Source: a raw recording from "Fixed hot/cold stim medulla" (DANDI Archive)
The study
The authors image live larval zebrafish while the water flowing past them is warmed and cooled, and ask how neurons of the medulla represent hot and cold stimuli.

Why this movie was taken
It is one of many recordings; optical planes were recorded one after another, each during its own run of the same sequence. This is plane index 2 of fish 90 (5 days post fertilisation, nac -/-; Elavl3-H2B:GCaMP6s), aimed at the medulla; neighbouring regions may be in view. Each small spot is a neuronal nucleus, brighter when its neuron is active. One grey panel, 0-1068 s, 171 frames, each a 6.3 s average, so faster events are blurred. Pixels 0.893 µm (field about 400 µm). Approximate temperatures: 25 °C at start; cools to 19 (33-79 s); warms to 24.5 (by 107 s), 30 (139-165 s) and 33 (196-222 s); cools to 18.6 (309-416 s); warms to 25 (499-547 s) and 32 (628-667 s); cools to 26 (735-810 s) and 18.6 (870-924 s); warms to 27.6 (973-1012 s); dips to 25 (by 1052 s), then warms to 28.6. Contrast is fixed. No motion or bleaching correction; focus can drift, so brightness changes may reflect movement. Orientation may be rotated or mirrored. Not chosen for its content; may be uneventful.

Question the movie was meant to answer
Does nuclear calcium signal in this plane change with water temperature, and if so, where and when?

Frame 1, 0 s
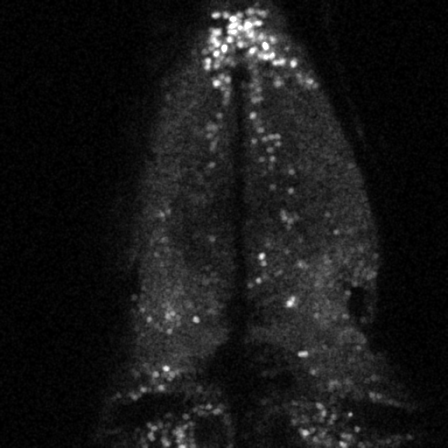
This is the brainstem of a living larval zebrafish, where neurons of the medulla receive sensory input, including temperature signals relayed from peripheral thermosensory neurons such as those of the trigeminal ganglion, and help turn it into swimming commands. When a neuron fires, calcium entering the soma reaches the nucleus, and H2B-bound GCaMP6s brightens there. It decays over seconds, so it reports sustained or recent activity rather than single spikes. Warming and cooling will test whether neurons follow absolute temperature, its direction or rate of change, or adapt.

The two halves flank a dark midline and contain few bright nuclei amid broad dim tissue, as expected of a ventral plane rich in axons and dendrites. The narrow end, packed with bright nuclei, is probably the caudal medulla, perhaps including the inferior olive. The paired cell groups beyond the wide end may be hypothalamic lobes, though orientation is unconfirmed.

At 25 °C, before cooling, the fish is at baseline. The caudal cluster is brightest, and isolated bright nuclei lie in both halves without clear mirror symmetry. One frame cannot tell whether these neurons are tonically active, express more indicator or simply sit better in focus; their changes with temperature will be the test.

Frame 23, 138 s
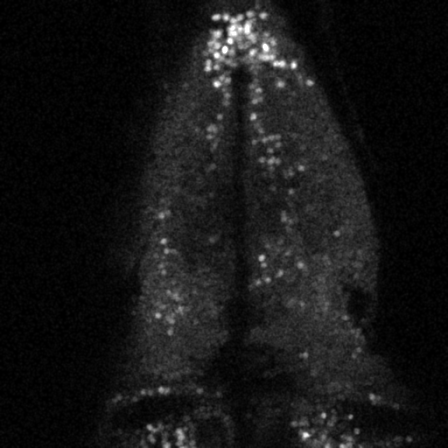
Cooling recruits neurons of the medulla, and rewarming releases them. As the water falls from 25 to 19 °C (33-79 s), paramedian columns flanking the midline begin brightening at 38-44 s, within the first 1-2 °C. More diffuse lateral patches near the wide end follow mostly from 50-75 s, and the paired groups beyond the wide end are latest. The columns roughly double their nuclear signal, peak at 82-88 s just after the coldest water, and are back at baseline by 113 s near 24.5 °C. The staggered onsets suggest populations with different cold thresholds, while slow nuclear calcium and GCaMP6s decay would account for the short lag at the peak. With no cold plateau, absolute cold and cooling rate cannot be separated. The columns might include reticulospinal or other premotor neurons, which could link cold to changed swimming.

A focus shift is an unlikely main cause, because the midline and tissue edges hold and nearly the original pattern of nuclei returns afterwards. The caudal cluster changes little, suggesting mostly baseline signal, although its brightest nuclei are clipped. From 113 to 138 s, with the water steady near 24.6 °C, no population changes together.

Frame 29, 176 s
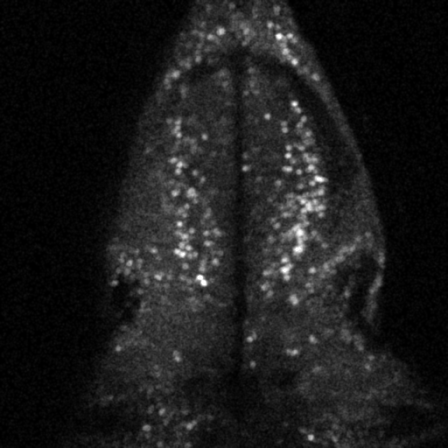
The hindbrain tissue in the optical plane is changing here, so the many bright nuclei that now form lateral columns in both halves should not be read as neurons switched on by heat. From 138 to 157 s, as the water warms from 24.6 to about 28 °C, the same neurons stay in view. Most paramedian and lateral nuclei keep their brightness and only a few change, so this first warmth recruits no broad population; the caudal cluster dims slightly.

At 163 s, near 29.5 °C, the tissue begins to shift, and by 170-176 s its anatomy differs: the dense caudal cluster gives way to a rim of cells beyond a dark arc, cavities open at both flanks, and the paired cell groups past the wide end disappear. Calcium cannot do that. The fish or its mount probably moved along the imaging axis as warming continued, through thermal expansion or perhaps a heat-evoked struggle. Neurons in the new layer may still respond to heat, but they lack a baseline here. The earlier cold response is not undermined, because the tissue held one layer throughout that cooling and rewarming.

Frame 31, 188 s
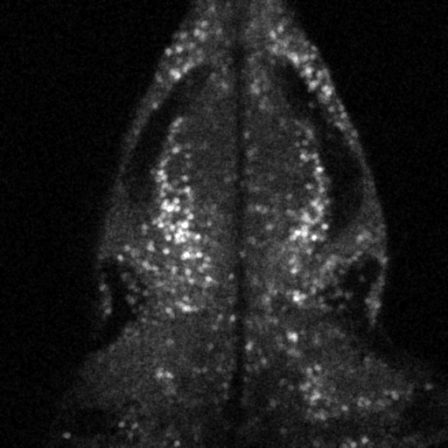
The hindbrain is still moving through the optical plane, so these 12 s, with the water easing from about 29.4 to 28.9 °C, cannot show which neurons respond to heat. The dark crescent seen on one side at 176 s widens, and a matching one opens on the other side by 188 s. Because one half shows each anatomical stage before the other, the brain is probably slightly tilted. The crescents may be fluid-filled spaces, but their identity is unconfirmed.

Neurons in the lateral columns now line the crescents' inner edges, while the rims outside gain nuclei. One column thins as the other fills in, which could pass for opposite responses but is better explained by different cells entering focus. The midline holds its place, arguing against a large sideways shift.

Continued movement makes a single brief struggle less likely than gradual displacement or repeated movements. Because warming has paused, the displacement would have to lag the water if its cause is thermal. Bright nuclei may still mark active neurons, but a heat response needs the same cells to stay in view.

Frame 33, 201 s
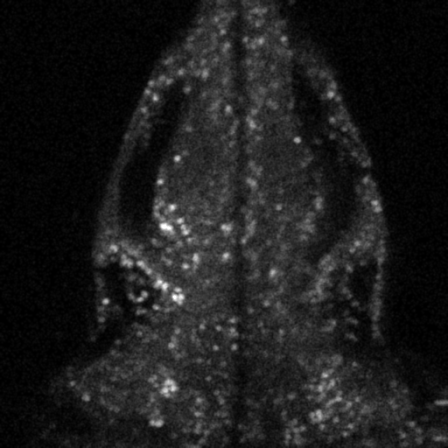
The hindbrain is still passing through the optical plane while the water stays near 29 °C, just starting to warm again after 196 s, so the emptying lateral columns should not be read as neurons silenced by heat. One column thins to scattered nuclei by 195 s while its partner stays crowded. By 201 s the first has nearly gone and only a cluster of neurons remains at the other's end. That stagger again fits a slightly tilted brain.

Nuclear GCaMP6s might dim this much in seconds if firing stopped, but calcium cannot explain the anatomy changing with it: the fluid-like crescents extend, near-midline nuclei appear, and one cavity toward the wide end gains a border of bright nuclei. The larger change comes between 195 and 201 s, suggesting uneven displacement, although anatomy can also change abruptly with depth.

Some of the remaining bright neurons may be heat-active, but they lack a baseline. Travel while the temperature is almost level fits a lagging mount, slow drift or repeated struggles about equally well.

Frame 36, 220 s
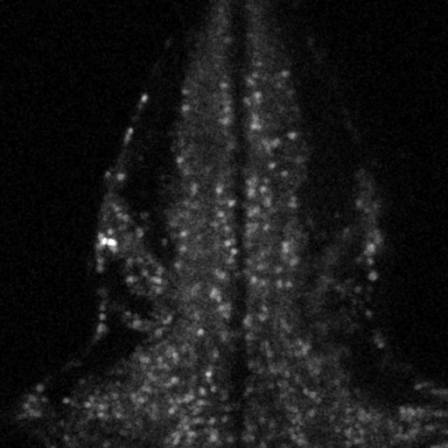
The hindbrain keeps travelling through the optical plane while the water warms from about 29.5 to 33 °C, so the nuclei now lining the midline are mostly newly exposed neurons rather than a population recruited by heat. The bright cluster along one crescent's inner edge persists to 214 s and is gone by 220 s. The outer rim meanwhile shrinks to thin strings of nuclei, first on one side and then the other, which again fits a tilted brain.

By 220 s the medulla is a narrower core with rows of nuclei in both halves. Larval hindbrain neurons are known to form longitudinal stripes of related cell types, so these may be such stripes, perhaps at a more dorsal level.

Movement now accompanies rapid warming, which suits thermal displacement of the fish or mount, but it also continued while the water eased, so slow drift or repeated struggles remain possible. The bright pair on the remaining rim could be active, but without a baseline neither heat activation nor silencing can be judged.

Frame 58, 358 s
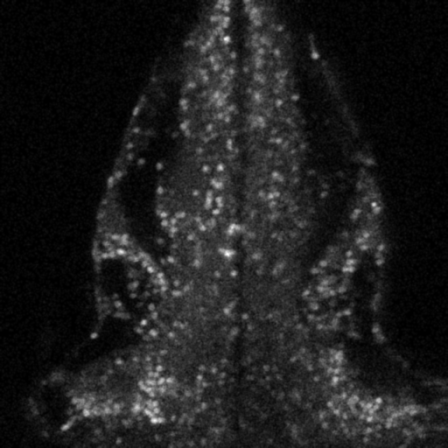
The hindbrain reaches the far point of its displacement in hot water and comes back as the water cools, which favours delayed thermal movement of the fish or mount over one-way drift. The medulla stays near its narrowest core from about 239 to 333 s, while the water drifts from 33 to 32 °C and then falls to 29 °C. It moves clearly back between 339 and 358 s, at about 28 to 26 °C, when nuclei-lined cavities reappear and the narrow end refills with neurons. That broad brightening comes with changing anatomy and is no evidence of cold activation.

During the hot plateau the tissue flips between nearby levels from frame to frame, so the paramedian rows brighten and dim with position. Frames of closely matched anatomy at 302 and 333 s show no shared change in these rows as cooling starts. Lateral nuclei beside one cavity brighten at 333-339 s, which could be early cold-driven firing or part of the same flipping. The bright tissue spanning the midline at 264 s may be active, but lacks a baseline, so sustained heat shows no demonstrable response here.

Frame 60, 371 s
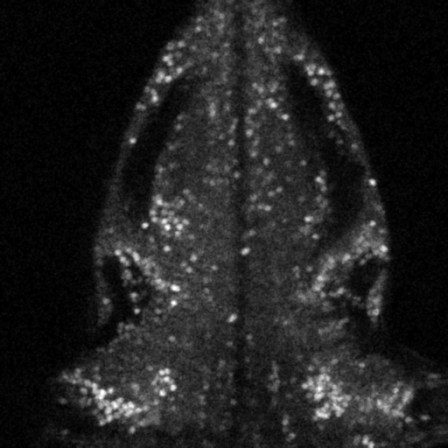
The hindbrain is still moving back through the optical plane while the water cools from about 26 to 24.4 °C, so the newly bright groups are mostly neurons coming into focus, not cells recruited by cold. Outer rims beyond the dark crescents, little more than strands near the narrow end at 358 s, fill with nuclei on both sides by 371 s. A short row on one crescent's inner edge at 364 s becomes a compact cluster, and the opposite edge gains nuclei only by 371 s. This roughly reverses the order seen during warming, and the stagger again fits a tilted brain.

Neurons packing the narrow end at 358 s thin out, so that refilling was a passing layer, not a return of the original caudal cluster. Reduced firing could dim cells, but not reshape the rims.

The return of earlier layers while the water cools supports a reversible thermal displacement that trails the temperature. Some neurons may already be responding to the fall, but none stays in view long enough to show it.

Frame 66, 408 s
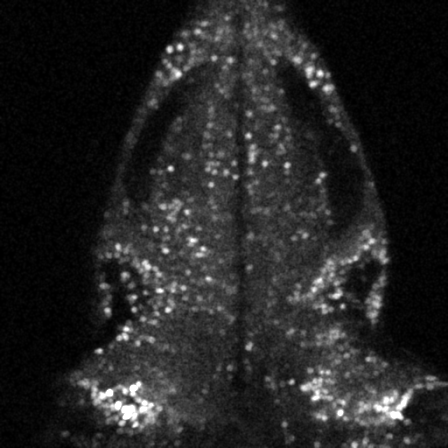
Many hindbrain neurons gain nuclear calcium signal as the water cools from 24 to below 20 °C, once the tissue stops travelling. It is nearly still from 371 to 377 s, then shifts by 383 s, most clearly on one side: a small ring of neurons near the wide end almost vanishes, the compact cluster at the crescent's inner edge loosens, and nuclei spread inward from the cavity lining. Such a jump during smooth cooling suggests a brief twitch or a slip of the mount, so the cells that appear with it are probably newly focused.

From 383 to 408 s, however, the anatomy holds and individual nuclei can be followed. Cavity-lining and paramedian neurons brighten together by roughly 30-40%, and the far groups near the wide end by about 20%. This repeats the direction of the first cooling in another layer. The gradual, shared rise fits cold-driven firing better than the small remaining drift, although GCaMP's own modest brightening in cooler water could add to it. Not every cell takes part: some lateral nuclei fade. Ongoing cooling leaves absolute cold and cooling rate unseparated.

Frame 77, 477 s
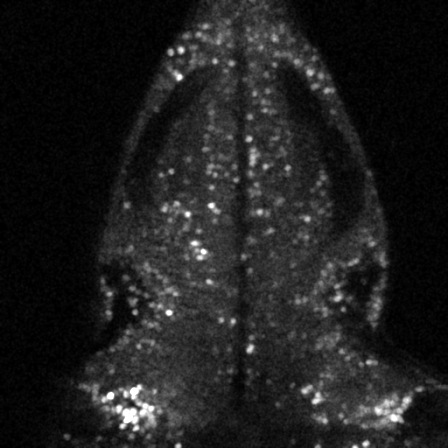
Cold-recruited neurons reach their peak as cooling ends, then many lose nuclear calcium signal although the water stays near 18.5 °C. Cavity-lining neurons peak around 415 s, and signal across the plane peaks at about 421 s. By 477 s the linings have lost nearly half their signal over local background. Paramedian neurons peak slightly later, at 421-440 s, and fall only about an eighth; the far cluster behaves similarly.

The decline takes about a minute, longer than the indicator's decay over seconds, and constant temperature rules out thermal dimming of GCaMP. It therefore fits firing that adapts to sustained cold or depends on cooling itself, most strongly in the cavity linings and less in the paramedian neurons. Crescents, cavities and most nuclei remain recognisable, but a slow drift of the tissue continues, so some loss could be gradual refocusing.

Individual neurons differ from the group. One near-midline neuron lights up by 427 s and remains active, with fluctuations, to 477 s, while neighbours change little. It may be driven by something other than temperature, such as swimming attempts.

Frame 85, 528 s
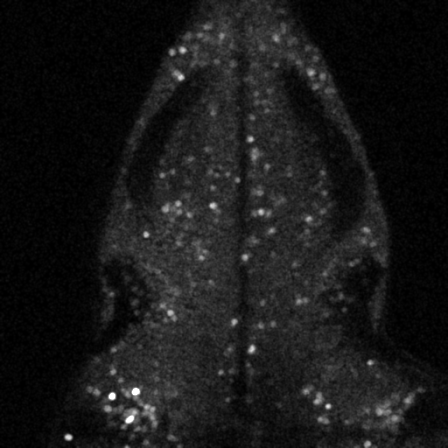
Many hindbrain neurons lose nuclear calcium signal together as the water begins to rewarm. From 477 to 503 s, near 18.4 °C, the paramedian rows hold and the cavity linings dim only slowly. Warming starts at about 499 s, and by 528 s, near 22 °C, the rows have lost about half their signal, the linings are faint and the cluster beyond the wide end is reduced to a few bright nuclei.

This timing fits the end of cold-driven firing, with slow nuclear decay smoothing the fall. Paramedian neurons, which kept most of their signal through the cold plateau and drop on rewarming, behave more like reporters of sustained cold; the linings had already declined before warming. Crescents and cavities keep their outlines, but slight refocusing may add to the loss. GCaMP's dimming over this 4 °C rise is probably too small to halve the signal.

Not every cell dims: two nuclei in the cluster stay bright, a lateral neuron appears at 509 s and persists, and a pair beside the midline becomes visible by 528 s. They may be active or newly in focus.

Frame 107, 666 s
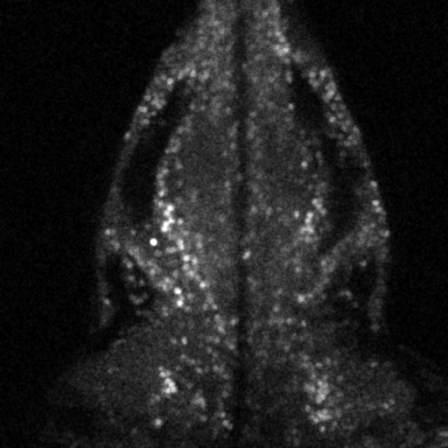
Nuclear calcium signal in the medulla falls to its low point as the water reaches about 25 °C, and the tissue moves again only slowly until late in the next warming. By 547-559 s the paramedian rows and cavity linings are sparse, completing their decline from cold. During the steady 25 °C that follows, the cluster beyond the wide end brightens briefly at 578 s and then breaks up by 597 s, while near-midline neurons and compact far groups appear by 609-622 s. These exchanges accompany gradual changes in anatomy, so slow refocusing is likely.

Warming from 25 toward 31 °C (628-660 s) produces no collective brightening. Then, between 660 and 666 s near 31 °C, the lateral columns and outer rims fill with nuclei, the haze between nuclei rises and the narrow end changes shape. The step resembles the layer seen at 195 s, so these neurons are more likely coming into view than being recruited by heat. The very bright nucleus beside one cavity may be active, but lacks a secure baseline. Movement again begins near 30 °C, supporting a thermal displacement.

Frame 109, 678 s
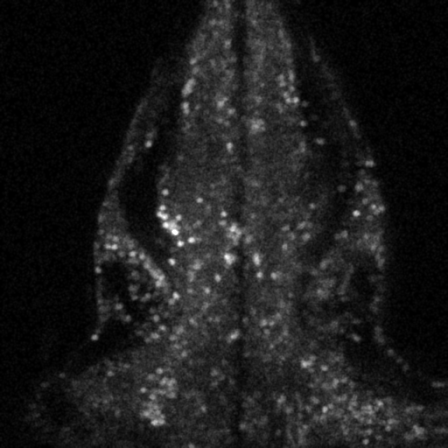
The hindbrain keeps travelling through the optical plane as heating ends and the water settles near 32 °C, so the emptying rims and columns are not neurons switching off with the heat. Both outer rims, packed with nuclei at 666 s, fade at 672 s and are mostly thin strands toward the narrow end by 678 s. One lateral column loses its nuclei by 672 s, while its partner shrinks to a compact bright cluster at the crescent's inner edge.

Near-midline nuclei and neurons around one cavity appear in the same step. This closely repeats the order seen at 195-214 s, when the water was warming through 29-32 °C, which supports a reproducible, lagging thermal displacement of a tilted brain more than random struggles.

A compact cluster also appeared at this edge at 371 s, when the water was near 24 °C and cooling, so its brightness probably reflects strong expression or ongoing activity rather than heat. The very bright nucleus beside the cavity is no longer prominent at 672 s; it may have stopped firing, but it probably left focus.

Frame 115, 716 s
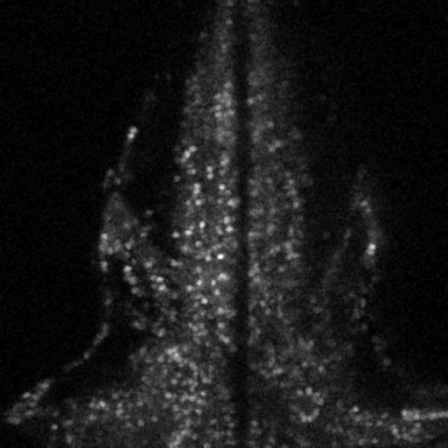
The hindbrain resumes its travel through the optical plane while the water holds near 32 °C, so the rows of nuclei now crowding the medulla are mostly newly exposed neurons, not cells activated by a change in temperature. From 678 to 697 s the same layer largely holds. The compact cluster at the crescent's edge dims at 685 s and recovers by 691 s, but the nearby cavity lining changes with it, pointing to a brief movement, probably a twitch, more than a pause in firing.

Between 704 and 716 s the cluster disappears, paramedian nuclei multiply, the outer rims shrink to strands and the core narrows. Some nuclei look smeared at 704-710 s, as if tissue moved within each average. The result resembles the 220-226 s layers, reached near 33 °C, including a bright group on one rim. The medulla thus returns to a similar level in both heatings, and its continued travel on the plateau supports a lagging displacement. One half's rows are much brighter, which fits a tilted brain, but uneven activity cannot be excluded.

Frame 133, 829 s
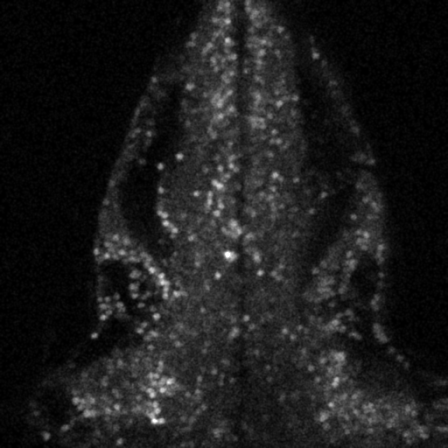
The hindbrain reaches another far point of its displacement and then reverses, so most neurons that appear or vanish here are entering or leaving focus. The core is narrowest at 773-792 s, while the water cools from about 29 to 27 °C, and by 804-810 s, near 26 °C, the tissue is back close to its 741-754 s level. By 829 s it has moved well past, with the water almost steady near 25 °C, exposing filled rims, dark crescents and nuclei-lined cavities. After the first heating the same reversal also came during cooling and about 1-2 °C warmer, so the mount follows temperature with a variable lag.

The fair match of 716-754 s with 804-810 s permits one cautious comparison. Neurons lining one cavity brighten by about a third as the water cools from 32 to 26 °C, while one half's paramedian rows fluctuate from frame to frame. The linings may be responding to cooling, but a small depth mismatch remains possible. The intense near-midline nuclei at 773-792 s could be active or strongly expressing. The bright nucleus near there at 829 s lies in a different layer and cannot be assumed to be the same cell.

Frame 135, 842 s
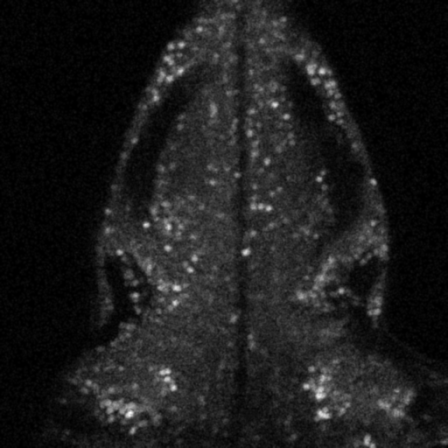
The hindbrain keeps moving back through the optical plane while the water is almost steady near 25 °C, so neurons are mainly being exchanged here, not recruited or silenced by cold. Nuclei fill the outer rim near the narrow end on one side by 836 s and on both by 842 s, while the crescents lengthen and the packed narrow end thins. A row at one crescent's inner edge thickens into a cluster at 836 s, then loosens as nuclei spread inward.

The same layers passed in the same order and at nearly the same pace at 358-371 s, when the water was cooling through 26 to 24 °C. Meeting them at a similar temperature in both cycles ties this part of the displacement closely to temperature.

That match also allows a comparison of firing. At 842 s the neurons lining one cavity are about 30% dimmer than at 371 s, although one paramedian row is equally bright. The linings may be less active because cooling has now slowed, which would fit sensitivity to cooling rate, but a small depth difference could contribute. The intense near-midline nucleus dims sharply by 836 s; it may have stopped firing, but leaving focus is likelier.

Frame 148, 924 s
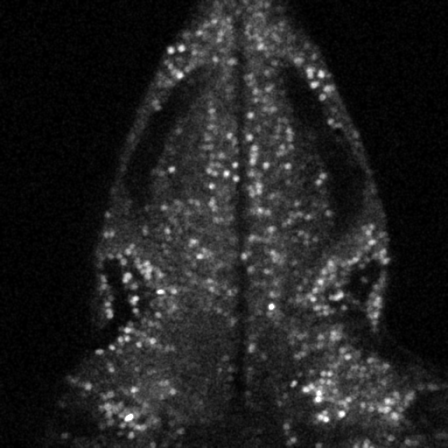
Many hindbrain neurons gain nuclear calcium signal while the water cools from 24.6 to 18.6 °C, the clearest repeat of the cold response. While the water drifts just below 25 °C, signal sags slightly across the tissue to 867 s. Cooling starts at about 870 s, a few cells respond by 886-892 s near 22 °C, and from 898 s paramedian rows, cavity linings and far groups beyond the wide end brighten together. By 924 s the linings and the rows have more than doubled over local background.

The tissue stays in one layer close to that of the previous cold period: many of the same nuclei are already faintly visible at 867 s in the same arrangement, so these are neurons becoming brighter, not new cells entering focus. The rise follows falling temperature, as in both earlier coolings, although absolute cold and cooling rate change together here and GCaMP itself brightens modestly in cooler water.

The response is not uniform: a bright lateral neuron at 854 s fades, and one near the midline rises more abruptly than its neighbours at 911-924 s. Slight drift and rising haze suggest that a little refocusing contributes.

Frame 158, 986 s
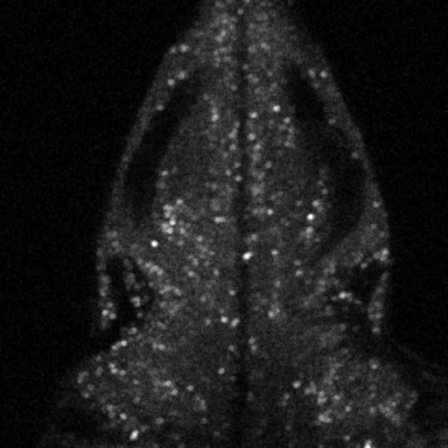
Cold-recruited neurons peak as cooling ends and then decline while the water is still near 18.4 °C, repeating the previous cold plateau. Cavity-lining neurons are brightest at 930-936 s and have lost about 40% of their signal over background by 974 s, whereas the paramedian rows lose only about a fifth. The same ordering at 427-477 s makes adaptation, or sensitivity to cooling itself, more convincing than chance refocusing. Neither warming nor thermal dimming of GCaMP can explain a decline at constant temperature. The more lasting paramedian signal could report cold level.

Single cells depart from this pattern: the bright near-midline neuron fades by 955 s, while one across the midline lights up from 942 s and stays bright. A cell at that position was also active during the earlier cold plateau.

Warming begins at about 973 s. By 986 s, near 21.5 °C, the far cluster and rows weaken while a lateral group appears at one crescent's inner edge. The loss is in the direction expected from the previous rewarming, but the exchange of cells marks a depth slip, so the two cannot be separated.

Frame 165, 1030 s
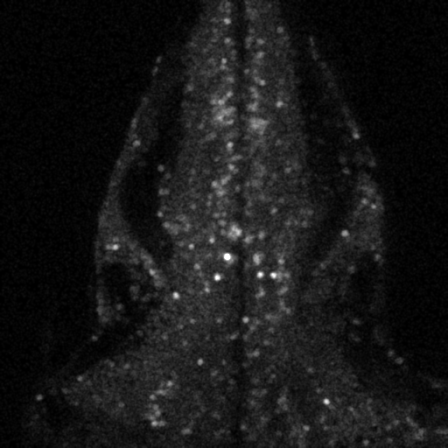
Many hindbrain neurons lose nuclear calcium signal together as the water warms rapidly from 21.5 to 27.6 °C. Between 986 and 1005 s, paramedian rows, cavity linings and groups beyond the wide end all weaken while the crescents keep their form. A brief jolt interrupts this at 993 s, when one lateral nucleus disappears and then returns with its neighbours. That group is dimmer in the same arrangement at 999 and 1005 s, so the end of cold-driven firing is a likely cause, as in the earlier rewarmings. The diffuse tissue signal falls too, so a small refocus, poorer optics or GCaMP's dimming with warmth could contribute.

The next change, from 1018 to 1030 s on the plateau near 28 °C, is mainly renewed displacement. Bright nuclei appear toward the wide end on both sides, then others replace them near the midline; the rims thin to strands and the core narrows, resembling layers passed at 207 and 829 s. This layer is reached at a lower temperature than in the earlier heatings, so displacement does not require 32-33 °C. The intense near-midline nuclei may be active, but lack a baseline.

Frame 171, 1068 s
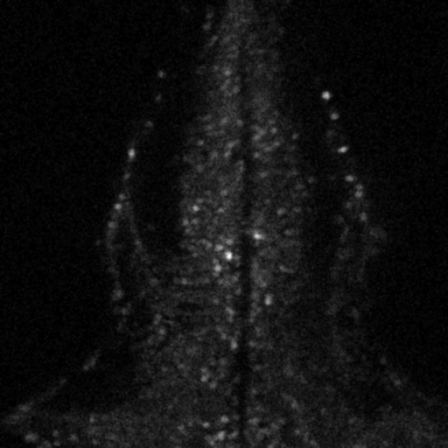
The hindbrain keeps travelling through the optical plane to the end, so the near-midline neurons that blaze and vanish are probably crossing focus, not responding to temperature. Several intense nuclei join those beside the midline at 1037 s, and some hold the same arrangement at 1043 s. By 1049 s a denser field of dimmer nuclei replaces them as the core changes shape. They lie in a different layer from the intense pair seen at 773-792 s, so the two groups are not the same cells, and neither has a baseline.

By 1062-1068 s most of the core is dim and the rims become strings of isolated nuclei, a layer close to that of 785 s. Travel runs outward while the water cools from 28 to 25 °C and continues as it warms again, so it follows neither immediate temperature nor its direction; a delayed effect of the preceding heating fits better.

The movie ends without a demonstrated heat response. Cold is different: paramedian, cavity-lining and far neurons brightened as the water cooled and dimmed with adaptation or rewarming, in layers stable enough to follow.

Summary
Neurons of the larval zebrafish medulla receive temperature signals relayed from peripheral thermosensory neurons and help shape swimming. When they fire, calcium reaches the nucleus and H2B-GCaMP6s brightens, decaying over seconds. At 0 s a densely labelled cluster, possibly the inferior olive, fills the narrow end. As the water first cooled (33-79 s), paramedian columns brightened from about 40 s, then lateral patches and far groups; all peaked at 82-88 s and faded by 113-119 s on rewarming.

From 163 s, near 29.5 °C, the hindbrain travelled through the optical plane, staying far displaced in the heat and returning as the water cooled (339-371 s). Similar excursions followed the later heatings (666-842 s and 1018-1068 s). The starting layer was not regained.

Between excursions, a similar layer returned twice and showed the same cold response. Paramedian, cavity-lining and far neurons brightened as the water cooled (383-421 and 892-930 s) and peaked as cooling ended. Cavity linings then lost much of their signal during steady 18.4 °C (421-496 and 936-974 s), while paramedian rows kept most of theirs until rewarming (503-547 and 980-1005 s).

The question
Yes for cold, not demonstrably for heat. Nuclear signal rose during all three coolings, in layers whose anatomy held: paramedian columns, lateral patches and far groups at 38-88 s, and paramedian rows, cavity linings and far groups at 383-421 and 892-930 s. In both cold plateaus the linings kept only about 40% of their rise and the paramedian rows about 75%. This suggests that linings adapt or follow cooling rate, while paramedian neurons report cold more steadily. GCaMP's modest temperature dependence cannot explain declines at constant temperature; slow refocusing may contribute, and also to the losses on rewarming, especially at 980-1005 s. Another larva of the series brightened during the same three coolings and declined on the plateaus, so the pattern is not peculiar to this mount. No heat response is established: warming at 139-157 s and 628-660 s recruited no population, and 163-371, 666-842 and 1018-1068 s are dominated by displacement.

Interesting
1. Cavity-lining and paramedian neurons may split cold into a phasic and a more tonic signal. Moderate confidence: the difference recurred in two plateaus, but drift could mimic part of it. Cooling at several rates to one final temperature, with volumetric imaging and a calcium-insensitive nuclear reference, would separate rate, adaptation and absolute cold.

2. One near-midline position lit up during both cold plateaus (about 427-477 and 942-986 s), out of step with its neighbours. It could be an individual premotor neuron active during swimming attempts in the cold. Confidence is low, since small depth shifts mimic such changes. Faster imaging with tail or motor-nerve recording, plus reticulospinal backfills, would test it.

3. The hindbrain passed similar layers in each thermal cycle, returning through them near 26-24 °C both times. That it moves with the thermal cycle is fairly certain; the cause is not. Mount expansion is likeliest, with struggles adding jolts such as those at 383 and 993 s. Because the displacement hides neurons exactly when the water is hot, heat responses may be missed here; another plane of this fish was brightest in the heat. Comparing paralysed fish and embedded beads would test the cause.

